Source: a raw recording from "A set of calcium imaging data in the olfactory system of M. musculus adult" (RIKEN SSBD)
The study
In vivo two-photon GCaMP imaging of the adult mouse olfactory system, from sensory neurons to mitral/tufted cells, comparing activity during nasal airflow and during odors at several dilutions.

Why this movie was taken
One of many trials, not chosen for what it shows, so it may be uneventful. The mouse is living and tracheotomized, with artificial sniffing, one cycle per 0.6 s (inferred). GCaMP3 reports calcium in olfactory bulb mitral/tufted cells (dendrites in glomeruli, inferred). Odor: valeraldehyde 1:100 (inferred from the label) for 12 s; stimulus times are not recorded, onset near 55 s is inferred from other trials of the series, so offset would be near 67 s. Both panels show the same 346 x 24 µm strip: top, fluorescence (gray); bottom, dF/F against 48-53 s (black no change, red to yellow to white increase, blue to cyan decrease; 4 µm blur, detector offset not subtracted). 293 frames, 0.096 s apart, each the mean of 3 scans, cover 48.0-75.9 s of an 81 s recording. No motion or bleaching correction; no breathing trace.

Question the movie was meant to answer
Does fluorescence in this strip change around the odor period or with the sniff cycle, and if so where, when and in which direction?

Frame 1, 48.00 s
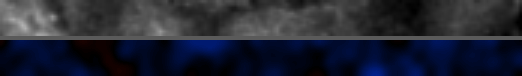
Mitral and tufted cells, the output neurons of the olfactory bulb, are being filmed here, probably through their dendritic tufts in glomeruli. Each glomerulus gathers axons from sensory neurons sharing one odorant receptor. Those axons release glutamate onto the tufts, while periglomerular and other interneurons shape the response by inhibition. Tuft depolarization and spiking admit calcium, which GCaMP3 reports with a lag of some hundreds of milliseconds. Many sensory neurons are also known to respond to the pressure of airflow, so artificial sniffing alone can drive or pace the bulb. Valeraldehyde, expected near 55 s, will test whether odor adds to, suppresses or retimes that activity.

For now the tissue is at rest apart from the imposed airflow. GCaMP3 fluorescence forms several hazy patches separated by dimmer gaps, the brightest at one end with small bright spots; these are plausibly neighbouring glomerular neuropils, though so narrow a strip cannot outline them. Calcium signal lies slightly below its pre-odor mean across much of the strip, with a faint rise in one small area. That could be a low phase of the sniff cycle, spontaneous fluctuation or photon noise, and one frame cannot separate them. No odor response is present.

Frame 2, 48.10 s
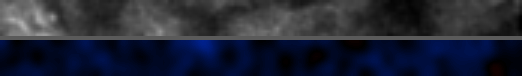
The mitral/tufted dendrites stay at their airflow-only baseline, with no calcium event in this 0.1 s. The faint rise noted earlier, beside the brightest neuropil patch, has already turned to a slight decrease. GCaMP3 typically takes hundreds of milliseconds to decay after calcium falls, so so quick a reversal is more likely photon noise or slight tissue movement than a dendritic transient ending; that rise should not be counted as activity.

The shallow deficit across most of the strip persists, and it is strongest again in the dim gap beyond the second patch. Because it is shared by several putative glomeruli, it could be a common low phase of airflow-driven input, but slow baseline drift or a small focus shift would look the same. Two frames span only about a sixth of a 0.6 s sniff cycle, so pacing by airflow remains untested.

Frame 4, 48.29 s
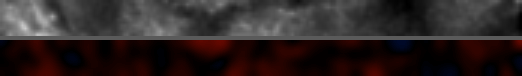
The mitral/tufted tufts shift together from slightly below their pre-odor mean to slightly above it in about 0.2 s. The deficit weakens patchily at first, then nearly the whole strip shows a faint GCaMP3 increase. A swing shared by several putative glomeruli argues against spontaneous firing in one cell, and makes the slow drift suggested earlier an unlikely explanation. Its speed would fit the rising phase of a 0.6 s sniff cycle, if airflow-sensitive sensory neurons are exciting many glomeruli at once, but a single upswing cannot show a rhythm.

Tissue movement is a serious rival. The rise is strongest at the edge of the dim gap beyond the second neuropil patch, where the deficit had also been deepest, and there the gap's outline changes as brighter neuropil comes into view along its border. Breathing or heartbeat could shift the bulb this way. Calcium entry therefore remains possible but unproven, and odor is not yet expected.

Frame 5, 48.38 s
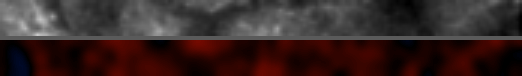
The mitral/tufted tufts continue the shared rise rather than dropping back, and the weak GCaMP3 increase now fills in much of the dimmer neuropil between the two brightest patches as well as the patches farther along. The climb from deficit to excess has lasted about 0.3 s, half a sniff cycle. This persistence makes photon noise alone a poorer explanation. It would suit dendritic calcium building up after airflow excites sensory neurons feeding several glomeruli, and such a signal should subside and return about every 0.6 s.

The brightest patch does not share this further rise. Its outer flank falls below baseline and the patch as a whole already slips back from its value at 48.29 s, while most other neuropil gains another 2-4%. Earlier sensory drive in this glomerulus, local inhibition or a slight displacement of its fine texture could each do this, and one step cannot separate them. Sideways movement explains the diffuse, strip-wide rise less easily, though a focus shift still could. Odor is not yet expected.

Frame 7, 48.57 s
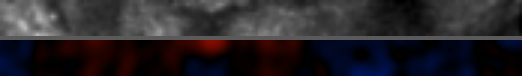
The mitral/tufted tufts are losing the shared rise, but not in step. The brightest patch turned first and is back at or below baseline by 48.48 s. Within about 0.2 s the GCaMP3 signal of the farther, dimmer patches falls from slightly above baseline to slightly below, whereas the second patch and its neighbour past the gap fade but stay weakly positive. A swing from deficit to excess and partly back in just under 0.6 s fits one sniff cycle. If calcium is responsible, glomeruli may differ in airflow drive or timing, as sensory neurons are known to do. The speed does not rule calcium out: GCaMP3's reported decay constant is about 150 ms from high calcium, though it has not been reported at other calcium levels (PMC4429559). One incomplete cycle cannot establish the cause.

Movement may explain one place better. The neuropil bordering the dim gap stays strongly positive while the gap beside it turns negative, a pairing expected when an edge shifts. A tilt or focus change could also produce the split along the strip. No odor is expected yet.

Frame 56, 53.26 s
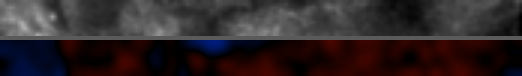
The mitral/tufted tufts have kept their airflow-only state over these 4.7 s, with no lasting change across the strip. The shared swing recurs about every 0.6 s throughout, roughly eight times, moving GCaMP3 signal by about 3-4% either side of baseline. In the cycle just seen it sinks along the whole strip near 52.9 s, then climbs within about 0.3 s to a weak excess that most of the neuropil still holds. So regular a rhythm at the imposed rate favours a drive tied to nasal airflow. Sensory axons of about half of all glomeruli respond to airflow in other work (reviewed in PMC13116878), and could be pacing dendritic calcium here. Sideways displacement at this rhythm is only about 0.1 µm or less in the textured patches, too little to explain it; rhythmic focus change remains possible.

The glomerular territories do not swing together. The brightest patch reaches its peak about 0.1 s before the rest, and in this last cycle it stays mostly below baseline. Different airflow timing or tilting tissue could cause the lead. The neuropil edge at the dim gap, strongly positive during the earlier shared rise, is now negative during this one, so its signal more likely reflects slow tissue displacement than airflow-driven calcium. Odor is not yet expected.

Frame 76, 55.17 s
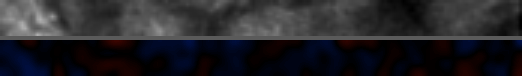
The mitral/tufted tufts pass through another weak swing and end near their pre-odor mean, with no sustained valeraldehyde response yet. GCaMP3 signal dips across much of the strip near 54.7 s, turns broadly positive by 54.98 s and is patchy around baseline again by 55.17 s. This low follows the one near 52.9 s by about 1.8 s, three sniff cycles, which strengthens the case for pacing by airflow, though still not for calcium over rhythmic tissue movement. The strongest rise, between the brightest and second patches, falls close to the inferred odor onset but fades within 0.2 s, so it is better read as part of this swing.

The brightest patch again rises about 0.1-0.2 s before the rest and falls first, as in the earlier airflow cycles. Glomeruli could differ in airflow timing, but tilting tissue could do the same. With onset uncertain and GCaMP3 slow, an odor response may still follow.

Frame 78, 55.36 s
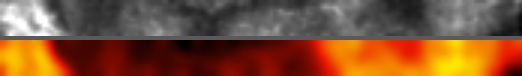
The mitral/tufted tufts now respond strongly in selected glomerular territories, very probably to valeraldehyde. Within 0.1 s GCaMP3 signal rises together in the brightest patch and in the far third of the strip, and by 55.36 s both have climbed steeply, most of all in the last patch. The intervening second patch and its neighbour past the gap first stay at baseline, then show only a weak rise.

The texture brightens in place and the increase far exceeds the earlier swings, so tissue movement is a poor explanation. An inhalation probably delivered odor to sensory neurons whose receptors bind it; their glutamate would depolarize these tufts and admit calcium, while neighbouring glomeruli receive weaker input. The sharp borders fit such receptor-specific wiring. The weak middle rise could be a later response, scattered light or the airflow swing. The dim tissue between the far patches also rises, perhaps from out-of-focus dendrites. Whether this activity lasts or follows each sniff is still open.

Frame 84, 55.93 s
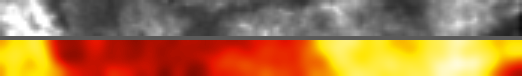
The mitral/tufted tufts follow their first strong odor response with what looks like a second, about one sniff later. Calcium signal in the brightest patch peaks near 55.5 s, falls partly by 55.83 s, then climbs again at 55.93 s. The far third peaks slightly later, keeps most of its gain and also turns up again. Because this upturn comes roughly 0.6 s after the first rise began, each inhalation probably renews receptor input before GCaMP3 has decayed, so responses build on one another. The brightest patch's deeper dip could reflect briefer input or stronger inhibition.

The second patch and its neighbour past the gap do respond, about 0.1-0.2 s later and more weakly, with a focus on the neighbour's small bright spots. They are still falling as the others rise again, which makes scattered light from those patches an unlikely sole cause. Weaker or slower sensory input, or recruitment through local circuits, would fit. One repeat cannot yet prove sniff-locking.

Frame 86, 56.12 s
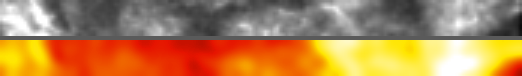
The tufts repeat the first response's sequence, which strengthens the case that each sniff renews the odor drive. The brightest patch holds its second calcium peak until 56.03 s and is already falling by 56.12 s. The last patch climbs beyond its earlier level and stays high, while the second patch and its neighbour past the gap turn from falling to rising, most clearly at 56.12 s. This order, again spanning 0.1-0.2 s, suggests that glomeruli differ in the timing and duration of their input. The last patch's higher level fits summation of successive sniffs within GCaMP3's slow decay.

The middle rise runs opposite to the brightest patch, so scatter from that patch cannot explain it. It is strongest around the neighbour's bright spots but also spreads through dim tissue, so weak odor input, airflow drive and out-of-focus dendrites may all contribute. The brightest patch's early fall could reflect briefer sensory input or local inhibition; calcium alone cannot tell which. Two cycles support sniff-locking, but without a breathing trace they do not prove it.

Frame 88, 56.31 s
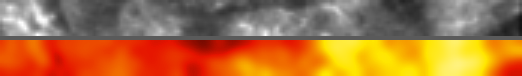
The tufts enter the trough after the second odor response, and their glomerular territories lose calcium signal at different rates. In the brightest patch GCaMP3 falls from about 72% to 41% above baseline within 0.2 s, to the level of the weakly responding middle, while its bright strands dim in place. The last patch starts down too, having only held its peak until 56.12 s, but stays far above baseline. Its sensory input or the resulting dendritic depolarization probably outlasts that in the brightest patch, where briefer input or stronger inhibition could cut calcium entry sooner.

The middle again lags: the second patch and its neighbour's bright spots peak near 56.22 s and are fading by 56.31 s, as the first patch continues down. The brightest patch's fall corresponds to a decay constant of about a third of a second, within reach of GCaMP3, whose reported constant is about 150 ms from high calcium (PMC4429559). It therefore needs no help from tissue movement, although the weak airflow swing may add to it, especially at the dim gap's border. If sniffs drive this, the brightest patch should climb again near 56.5 s.

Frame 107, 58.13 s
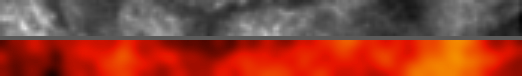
The tufts still answer valeraldehyde about once per sniff, but the response has weakened. At a similar point in the cycle, calcium signal in both the brightest patch and the far third is clearly lower than near 56.3 s, and the last patch's peak is lower too. The summation suggested earlier therefore did not keep building. Sensory adaptation, presynaptic inhibition of receptor axons or stronger local inhibition could each reduce the drive; bleaching or focus drift may contribute.

The timing strengthens sniff-locking. The brightest patch is low at 57.55 s, peaks at 57.75-57.84 s and is low again by 58.13 s, its strands brightening and dimming in place. The last patch rises with it but stays near its peak until 57.94 s and remains elevated in the trough. The second patch and its neighbour are lowest when these peak, then rise as they fall, while staying mostly above baseline. Receptor input arriving later in the sniff or phasic inhibition could cause this opposition, though rhythmic focus change may add to it.

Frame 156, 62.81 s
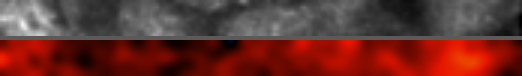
The tufts still follow valeraldehyde sniff by sniff, but most of their sustained calcium elevation has gone, though odor should still be flowing. Before the latest inhalation response, near 62.43 s, GCaMP3 signal is only slightly above baseline along the strip; even the last patch, which stayed more than 80% up in its early troughs, falls to about 15%. The brightest patch and far third then rise within 0.1 s, peak near 62.62 s and fall again, the last patch more slowly. This peak comes about 4.8 s after the one near 57.8 s, eight sniff cycles, which strengthens sniff-locking.

Adapting sensory neurons or growing presynaptic inhibition could shorten each burst of glutamate, leaving calcium time to clear between sniffs. After 30 s of odor in other mice, glomerular responses fell while responses to direct stimulation of the sensory axons did not, pointing to adaptation in the nose (PMC4585128). Slow bleaching or focus drift could lower the whole strip, but not spare the phasic peaks so selectively.

The second patch and its neighbour have lost most of their response. They sit only about 4-9% above baseline while the others peak, with a few small spots below it, then rise to 11-15% by 62.81 s. They show a later, weaker response and no suppression.

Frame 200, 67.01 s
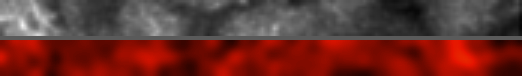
The tufts still give a phasic response to each sniff as the inferred end of valeraldehyde approaches, so adaptation has reshaped this response without abolishing it. From a trough near 66.63 s, only about 6-11% above baseline, calcium signal in the brightest patch and far third rises steeply within 0.1 s and peaks near 66.82 s. That is about 4.2 s, seven sniff cycles, after the 62.62 s peak, so the rhythm has held.

The last patch's peak has shrunk further, from about 48% to 36%, but its time course has not: about 0.2 s after the peak it keeps two thirds of its signal, as it did four seconds ago. Its sensory drive has therefore probably become weaker rather than briefer over this interval, as adaptation would predict; focus drift could contribute. The brightest patch has changed less, its peaks staying near 32-37%, so most of its adaptation was already complete.

The second patch and its neighbour stay about 10% above baseline during the peak and brighten to 17-18% afterward. Both the strong responders and this later middle response fall before the sniff, so one inhalation still resets the whole strip. Nothing yet marks odor offset.

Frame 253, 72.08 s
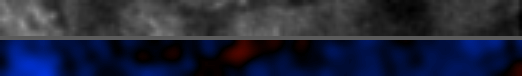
Valeraldehyde clears near 67.4 s, and the glomeruli leave it differently. The last full response peaks at 66.82 s; on the next sniff, near 67.4 s, the far third gives about half a response and the brightest patch none. By 67.9 s the brightest patch lies about 13% below baseline and holds there to 72.08 s, while the far third sinks about 5-7%. The brightest patch has also almost lost its airflow swing, to a fifth of its pre-odor size; the swing shrinks in the middle but persists in the far third. Undershoot and lost swing recur in three repeat trials of this field, which a shared focus change or bleaching would not explain. Adapted sensory neurons probably respond less to airflow; in other work, mitral/tufted suppression usually accompanied reduced glutamate input (PMC8059884). Lingering inhibition remains possible.

The weakly responding middle does something new. A thin branch in the second patch brightens as its surround returns to baseline and fades over several seconds, while another in the neighbour lights up near 67.6-67.9 s and is gone by 68.4 s. These are probably individual dendrites answering odor offset; some mitral/tufted cells do respond to falling concentration (PMC6397952). The same branches light up in repeat trials.

The far third's swing is back at its pre-odor phase, about 0.1 s later in the cycle than its odor peaks. The middle's odor peaks had come slightly later than its airflow peaks and were larger, so odor had retimed both.

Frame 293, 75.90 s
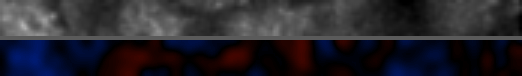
The mitral/tufted tufts have largely returned to the weak airflow-phase rhythm, with no odor-sized response in this last sniff cycle. The far third shows the swing best: its GCaMP3 signal is slightly raised at 75.33 s, sinks to a low near 75.71 s and is recovering at 75.90 s. Both turning points match the pre-odor rhythm after about 34-35 cycles, so the nasal airflow drive itself has continued. The swing has regained most of its pre-odor size in the second patch and its neighbour, and part of it in the brightest patch, where it had almost vanished after odor. Such patch-by-patch recovery favours returning sensory responsiveness or fading inhibition over rhythmic focus change, though movement may still contribute.

The brightest patch has climbed from about 14% to 8% below baseline, beginning with a step near 72.2 s, and the far third has recovered by a similar fraction. This weakens local bleaching as the cause. The second patch's bright branch, conspicuous after odor offset, dimmed to well under half its peak by 72-74 s and remains only weakly raised, as expected if an offset response of one dendrite is dying away; a small tissue shift may add to it.

Overall, odor added selective, adapting, sniff-paced increases to a weak shared rhythm, then left the strong responders below baseline; suppression during the odor itself remains unproven.

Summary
Sensory neurons sharing a receptor drive mitral/tufted dendrites in one glomerulus; GCaMP3 reports the resulting calcium. From 48 to 55.2 s these dendrites, under airflow alone, showed a weak strip-wide swing of about 3-4% every 0.6 s, the brightest patch leading by about 0.1 s. At about 55.26 s, calcium rose steeply in the brightest patch (to about 80%) and the far third (to about 130% in the last patch), probably because valeraldehyde reached receptors that bind it. The second patch and its neighbour past the gap rose about 0.1 s later and less. Sniff-spaced peaks followed, the first ones riding on a sustained elevation. That elevation shrank from about 56.4 s, and by 62.4 s the troughs approached baseline while phasic peaks continued, consistent with adaptation or growing inhibition. The last full response peaked at 66.82 s; the next sniff gave a half-sized response in the far third and none in the brightest patch. By 67.9 s both strong responders were below baseline, the brightest patch by about 13%, and its airflow swing nearly vanished until about 72 s. Both had recovered roughly halfway by 74-76 s. At odor offset, thin branches in the two middle patches brightened, one for under a second and one for several seconds.

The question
The movie answers clearly for odor and fairly well for sniffing. Fluorescence increases from about 55.3 to 67.6 s, strongly in the brightest patch and far third and weakly in the middle. Within this period it rises and falls every 0.6 s, the middle peaking about 0.2 s after the strong responders. A weaker swing at the same rate precedes and follows odor. It is locked to the airflow rate, and it shrank after odor in the brightest and middle patches but not in the far third; both facts favour calcium over rhythmic focus change without excluding it. Decreases follow odor in the strong responders; suppression during odor is not established. Three repeat trials of the same field show the same increases, order, undershoot and offset branches. Missing breathing and stimulus records limit the absolute timing.

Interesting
1. Odor retimes the glomeruli. The far third's peaks came about 0.1 s earlier in the cycle during odor than under airflow and returned afterward; the second patch's came up to 0.1 s later; the brightest patch's did not move. Repeat trials agree, so the shifts are fairly secure; whether sensory input or inhibition sets them is unknown. Imaging sensory axons and mitral/tufted tufts together with a sniff trace would test it.

2. Sustained and phasic components separate. In the last patch the troughs fell about tenfold during odor, the peak-to-trough swing only by about half, so adaptation may sharpen sniff timing. I am moderately confident, since bleaching cannot easily spare the peaks. After a 30 s odor, other work places such adaptation mainly in the nose (PMC4585128). Comparing sensory axon signals with and without GABA-B blockade could separate this from presynaptic inhibition.

3. Odor offset has its own responses. Strong responders undershoot, and the brightest one loses its airflow swing, as if adapted sensory neurons had stopped reporting airflow; individual branches in weak responders brighten, resembling the decrement-sensitive mitral/tufted cells known elsewhere (PMC6397952). Repetition across trials makes moderate confidence reasonable, but focus change is not excluded. Blank trials, a calcium-insensitive reference label and odor without nasal airflow afterward would test this.

